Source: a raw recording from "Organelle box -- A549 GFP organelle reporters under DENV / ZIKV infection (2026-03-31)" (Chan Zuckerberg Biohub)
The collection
Live A549 human lung adenocarcinoma cells, each well carrying one GFP-tagged organelle marker, were imaged every 6 h uninfected or after adding Dengue or Zika virus, so that organelles can be compared between conditions over time. For this marker there are 18 uninfected fields (wells A5, B5), 9 Dengue fields (C5) and 9 Zika fields (D5). Fields of one well may overlap and are not independent replicates.

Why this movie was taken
It is one uninfected control field, from well A5; nobody chose it for what it shows. Left panel: GFP-tagged CLTA, a marker for clathrin-coated vesicles, as a maximum projection that may not span the cells' whole depth, reduced in size, gamma 0.7, fixed contrast; the brightest parts can saturate. Right panel: label-free phase of the same field, one plane, reconstructed from brightfield. Spinning-disk confocal, 0.352 µm per pixel. Only 4 frames, at 0, 6, 12 and 18 h after the first; cells can move, divide or detach unseen between them. No correction for bleaching, drift or focus was added. The predicted nucleus and membrane channels are not shown.

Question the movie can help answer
Without virus, what do the cells and their CLTA-GFP signal look like over 18 h, and does anything change in number, shape, position, brightness or distribution?

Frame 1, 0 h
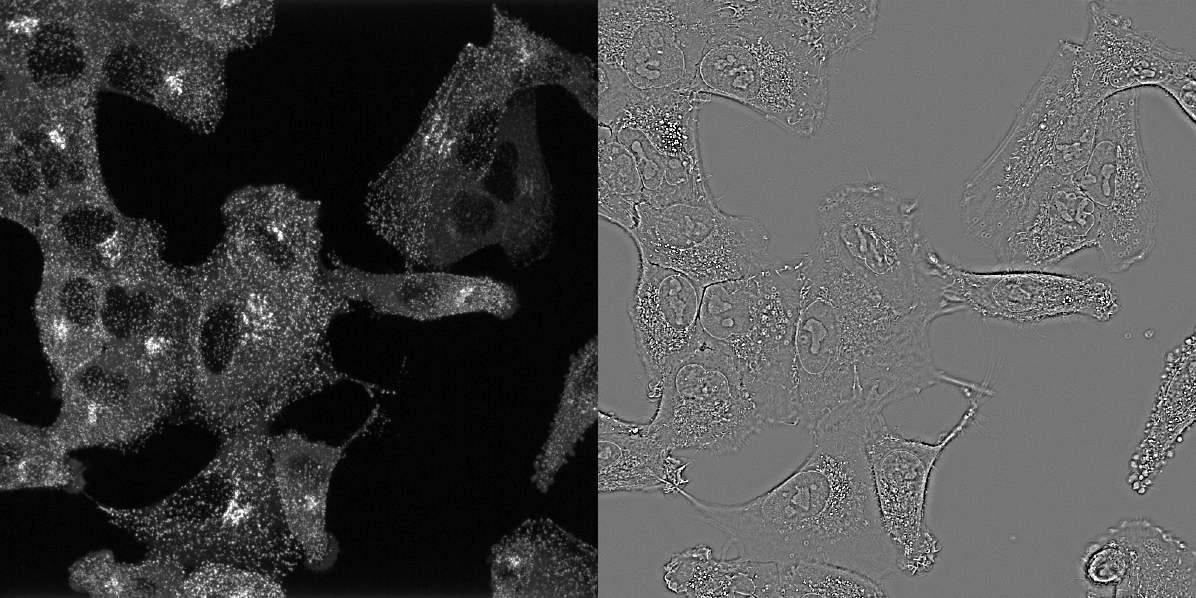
These A549 lung carcinoma cells carry GFP on clathrin light chain A, which binds clathrin heavy chain. Triskelia of the two cycle between a soluble cytosolic pool and coats that bud vesicles from the plasma membrane, trans-Golgi network and endosomes. In other cells, coated pits last about a minute and flat plaques several minutes (PMC2731173), so frames 6 h apart can show how clathrin is distributed but cannot follow any single coat. Dengue and Zika commonly enter through clathrin-coated pits; this uninfected well shows how much the marker and the cells vary without virus.

At the start the cells hold clathrin in the places where coats normally work, though one frame cannot show turnover. Scattered CLTA puncta, probably mostly coated pits and vesicles, cover the spread cells and extend along thin processes, while brighter clusters beside many nuclei fit coats at the trans-Golgi and nearby endosomes. Haze between puncta probably includes unassembled CLTA. Nuclei exclude that haze, and the dots across them probably lie on membrane above or below, merged by projection. Expression or assembly already differs between cells: two adjoining cells in the separate group are much dimmer, while a large cell below the sheet has coarse, bright puncta over little haze.

Phase shows flat, adherent cells with clear nucleoli, joined in a loose sheet with open substrate to grow into. Elongated cells and thin processes at its edges suggest motility, which one frame cannot prove.

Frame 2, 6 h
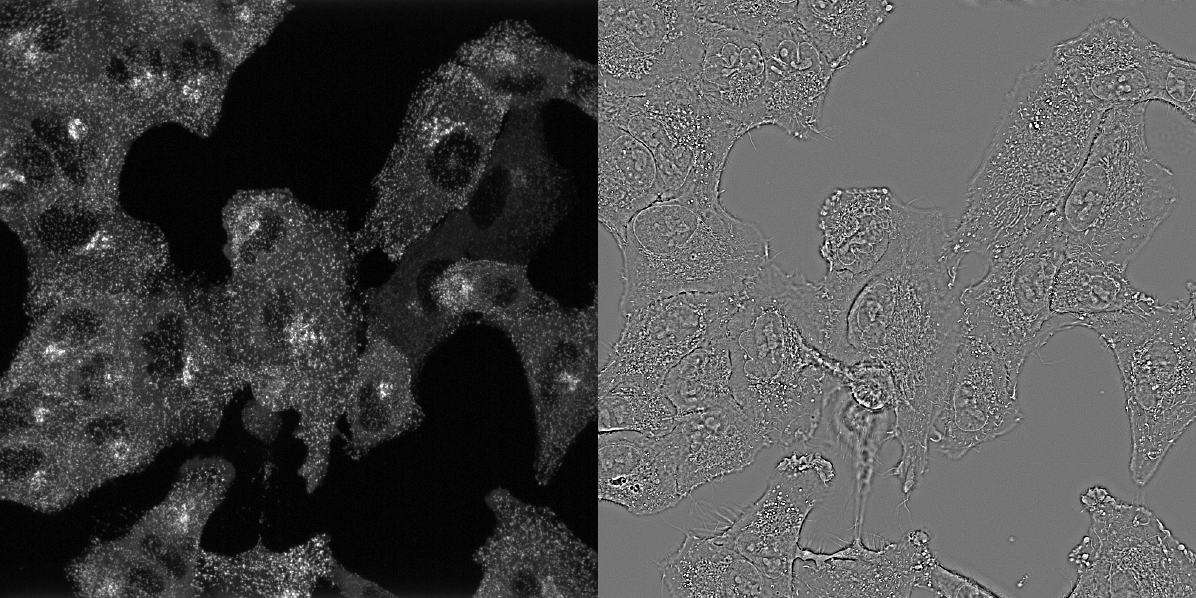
The cells are remodelling the loose sheet through migration and spreading, while their clathrin layout persists. Cells now bridge the gap to the formerly separate group, and the left sheet has spread into nearby open substrate. The large cell below it has moved or retracted; 6 h spacing prevents certain matching of cells. Two adjoining dim cells remain in the joined group, which favours low CLTA-GFP expression over a passing state.

At the sheet's lower edge, probably two abutting rounded bodies, each about 13 to 15 µm across, stand above the flat cells, tethered by strands to the sheet and to the cell below. The lower one has weak, mostly diffuse CLTA; the other overlaps the sheet, so its CLTA cannot be judged. A dividing cell or fresh daughters could look like this, as could a cell detaching or dying. Sparse puncta lie on vacated substrate, both along the strand and away from it, whereas substrate not covered in the earlier frame is almost free of them. They are probably membrane left during retraction. A neighbour's broad front has CLTA haze but few puncta, as expected of the ruffled, actin-rich margin seen in phase.

Two nuclei now sit where one was clear in the upper sheet, from division or migration. Puncta and perinuclear clusters persist in most cells, so moving cells probably maintain clathrin coats at both sites.

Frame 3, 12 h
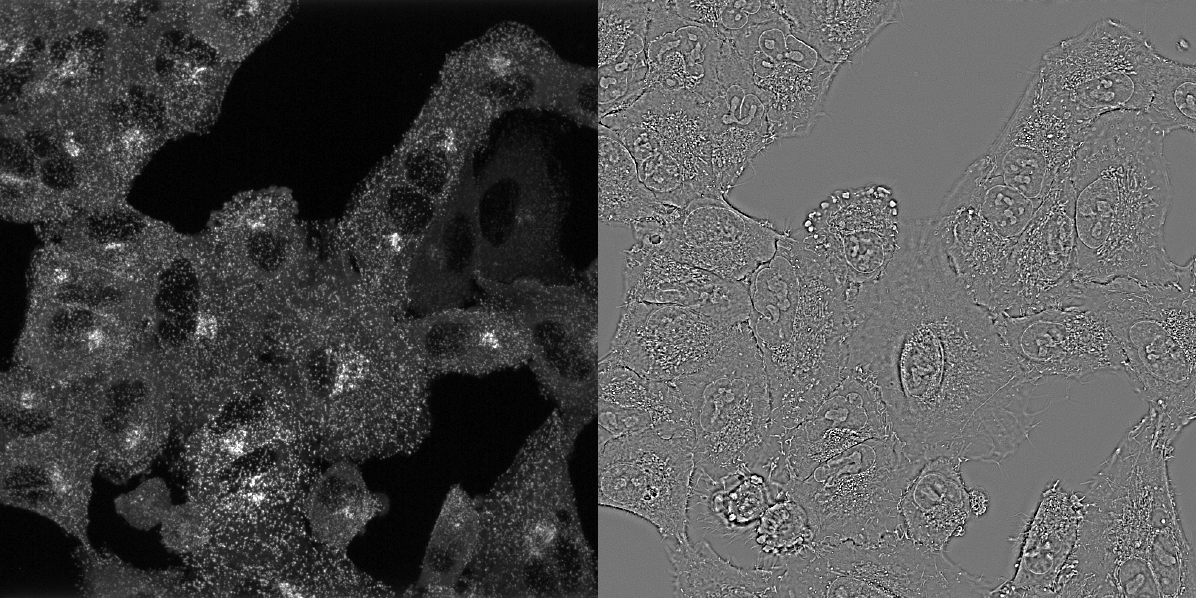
The cells keep closing the sheet through spreading and migration, probably with some division. The large central cell has lost its tail and fanned out over open substrate, with its perinuclear CLTA cluster between nucleus and new front. Cells with dense, coarse, bright puncta now fill the gap below it. They probably moved up from the lower group, where cells with the same coarse puncta were seen at 0 and 6 h.

In the upper right arm, two nuclei of about 190 µm² lie side by side where one of about 300 µm² was clear, with CLTA clusters at opposite ends. That fits daughter cells with rebuilt Golgi regions, though mitosis was missed and a neighbour could have moved in. Phase shows no clear border between them, so one binucleate cell is also possible.

The rounded bodies at the sheet's edge and their strands are gone. Nearby, two similar-sized, touching, blebbing cells with weak, mostly diffuse CLTA sit among fine fibres on the substrate. This fits new daughters somewhat better than dying cells, but does not exclude death, and no link to the earlier bodies can be shown.

Two dim cells persist side by side, further supporting low expression. Elsewhere the puncta and clusters remain, so clathrin organisation seems stable despite the rearrangement.

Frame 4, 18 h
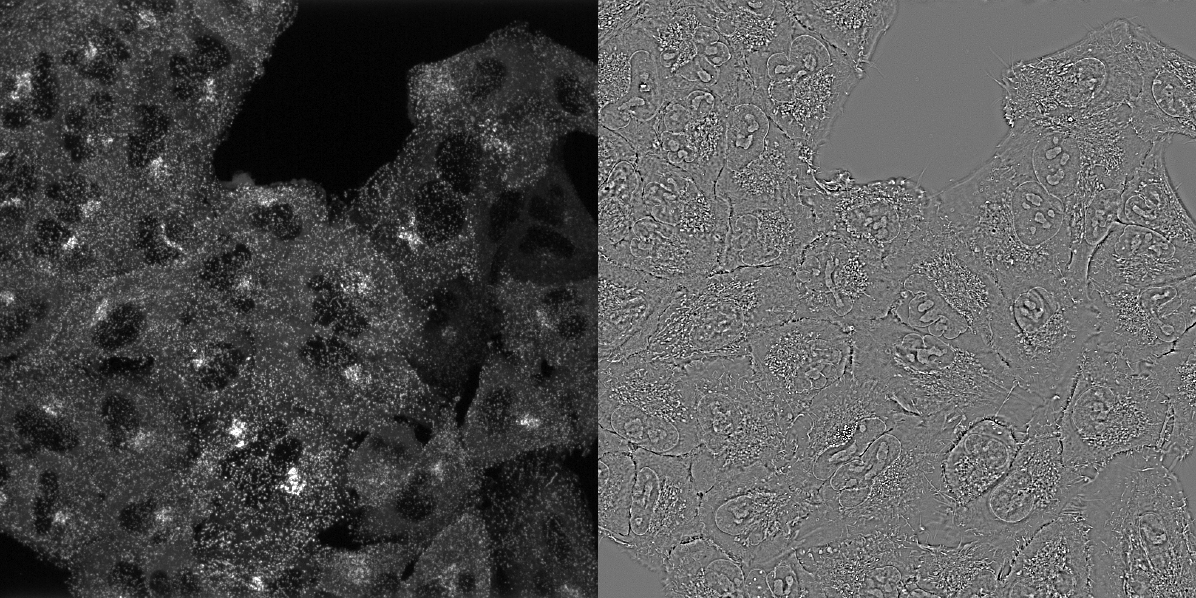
The cells have closed most of the sheet's gaps by spreading, migration and probably division, leaving one large open area at the top; they now cover about four fifths of the field, against half at 0 h. The large central cell's territory now holds two nuclei, each with its own CLTA cluster, where there was one of each. This fits division with rebuilt Golgi and endosomal regions, though mitosis fell between frames and a neighbour could have moved in.

The dim cells have also become more numerous: four dim nuclei now stand where two dim cells adjoined, one of them shifted beside the central pair. Two neighbouring ones are smaller than the large dim nucleus they replace. This fits division of the dim cells with low CLTA-GFP passed to the daughters, although dim cells could have entered from the field's edge.

The small blebbing pair is gone, and flat cells with puncta cover that area. No obvious remains are left, which favours daughters respreading over dying cells, although dead cells could have detached. Near the lower gap, a sharply outlined, compact cell has strong CLTA haze, but its nucleus keeps its envelope, so it is not in mid-mitosis; a similar cell stood nearby at 12 h.

Coarse-puncta cells persist below. CLTA puncta stand out about 12% less than at 0 h, and the other uninfected fields checked fade similarly. Over 18 h, cell number and position changed far more than clathrin layout, so infected wells should be compared at the same time point, crowding and expression.

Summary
Clathrin, marked here by GFP-CLTA, cycles between the cytosol and coats at the plasma membrane, trans-Golgi and endosomes. At 0 h, A549 cells form a loose sheet plus a separate group, with puncta scattered over each cell and brighter clusters beside many nuclei. By 6 h, migration and spreading have joined the two groups. Probably two abutting rounded bodies, one with mostly diffuse CLTA, are tethered by strands at the sheet's lower edge. By 12 h, those bodies are gone, the large central cell has fanned out over open substrate, and paired nuclei in the upper right arm suggest division. Two small, touching, blebbing cells have appeared below. By 18 h, flat cells occupy their place, the central territory holds two nuclei with separate clusters, the dim cells have gone from two to four nuclei, and the sheet has closed except for a large upper opening and smaller gaps. Mitosis itself was never clearly caught. Throughout, most cells keep both puncta and perinuclear clusters, consistent with continuing coat formation, although coat turnover is far too fast to follow here.

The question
The movie answers this largely for the cells and partly for clathrin. Cells cover about 49, 58, 69 and 82% of the field at 0, 6, 12 and 18 h, and nuclei roughly double, from a little over 20 to about 45 by eye, through spreading, probable division and entry from outside the field. Cells also change shape and position, most visibly in the joining by 6 h and the central cell's spreading at 12 h. CLTA distribution is broadly stable: puncta and perinuclear clusters appear in all four frames. Brightness differs strongly between cells, with dim cells present throughout. The median signal over the cells barely changes, but puncta contrast falls about 12% and the brightest signal about 20%, most steeply in the first 6 h. Three other uninfected fields fade similarly, including two that stayed sparser, so local crowding is unlikely to be the main cause. Bleaching, focus, or a change shared by all the wells, such as cells spreading or settling, could explain it; nothing here separates these. This single field cannot give division rates or vesicle dynamics.

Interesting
1. CLTA phenotype looks heritable. Dim cells show haze with few puncta and only a faint cluster, and two such cells at 0, 6 and 12 h become four dim nuclei at 18 h. Coarse, bright-puncta cells over little haze also recur in all four frames. Lineages may inherit different expression or coat assembly. The differences are clear, the lineage and cause uncertain. Track lineages and stain for clathrin heavy chain, AP-2 and total CLTA.

2. At 6 h, sparse puncta lie on vacated substrate, both beside the strand and away from it, and are many times rarer on substrate not covered in the earlier frame. Retracting cells may leave clathrin-bearing membrane or adhesive lattices behind. Confidence is moderate that they are left behind, low on what they are: in other cells retraction fibres carry integrin αVβ5 but hardly any AP-2 (PMC10920918), which argues against ordinary lattices. Image every minute by TIRF with membrane, AP-2 and integrin β5 markers.

3. In the upper right arm at 12 h, neighbouring nuclei have CLTA clusters at opposite ends, and still do at 18 h. Daughters may rebuild their Golgi and endosomal regions facing apart, perhaps helping them move apart. Confidence is low: sisterhood is unproven, no border shows between them, so this could be one binucleate cell, and the pattern could be chance. Image every five minutes with nuclear, membrane, TGN46 and centrosome markers, then measure cluster angles in confirmed sisters.

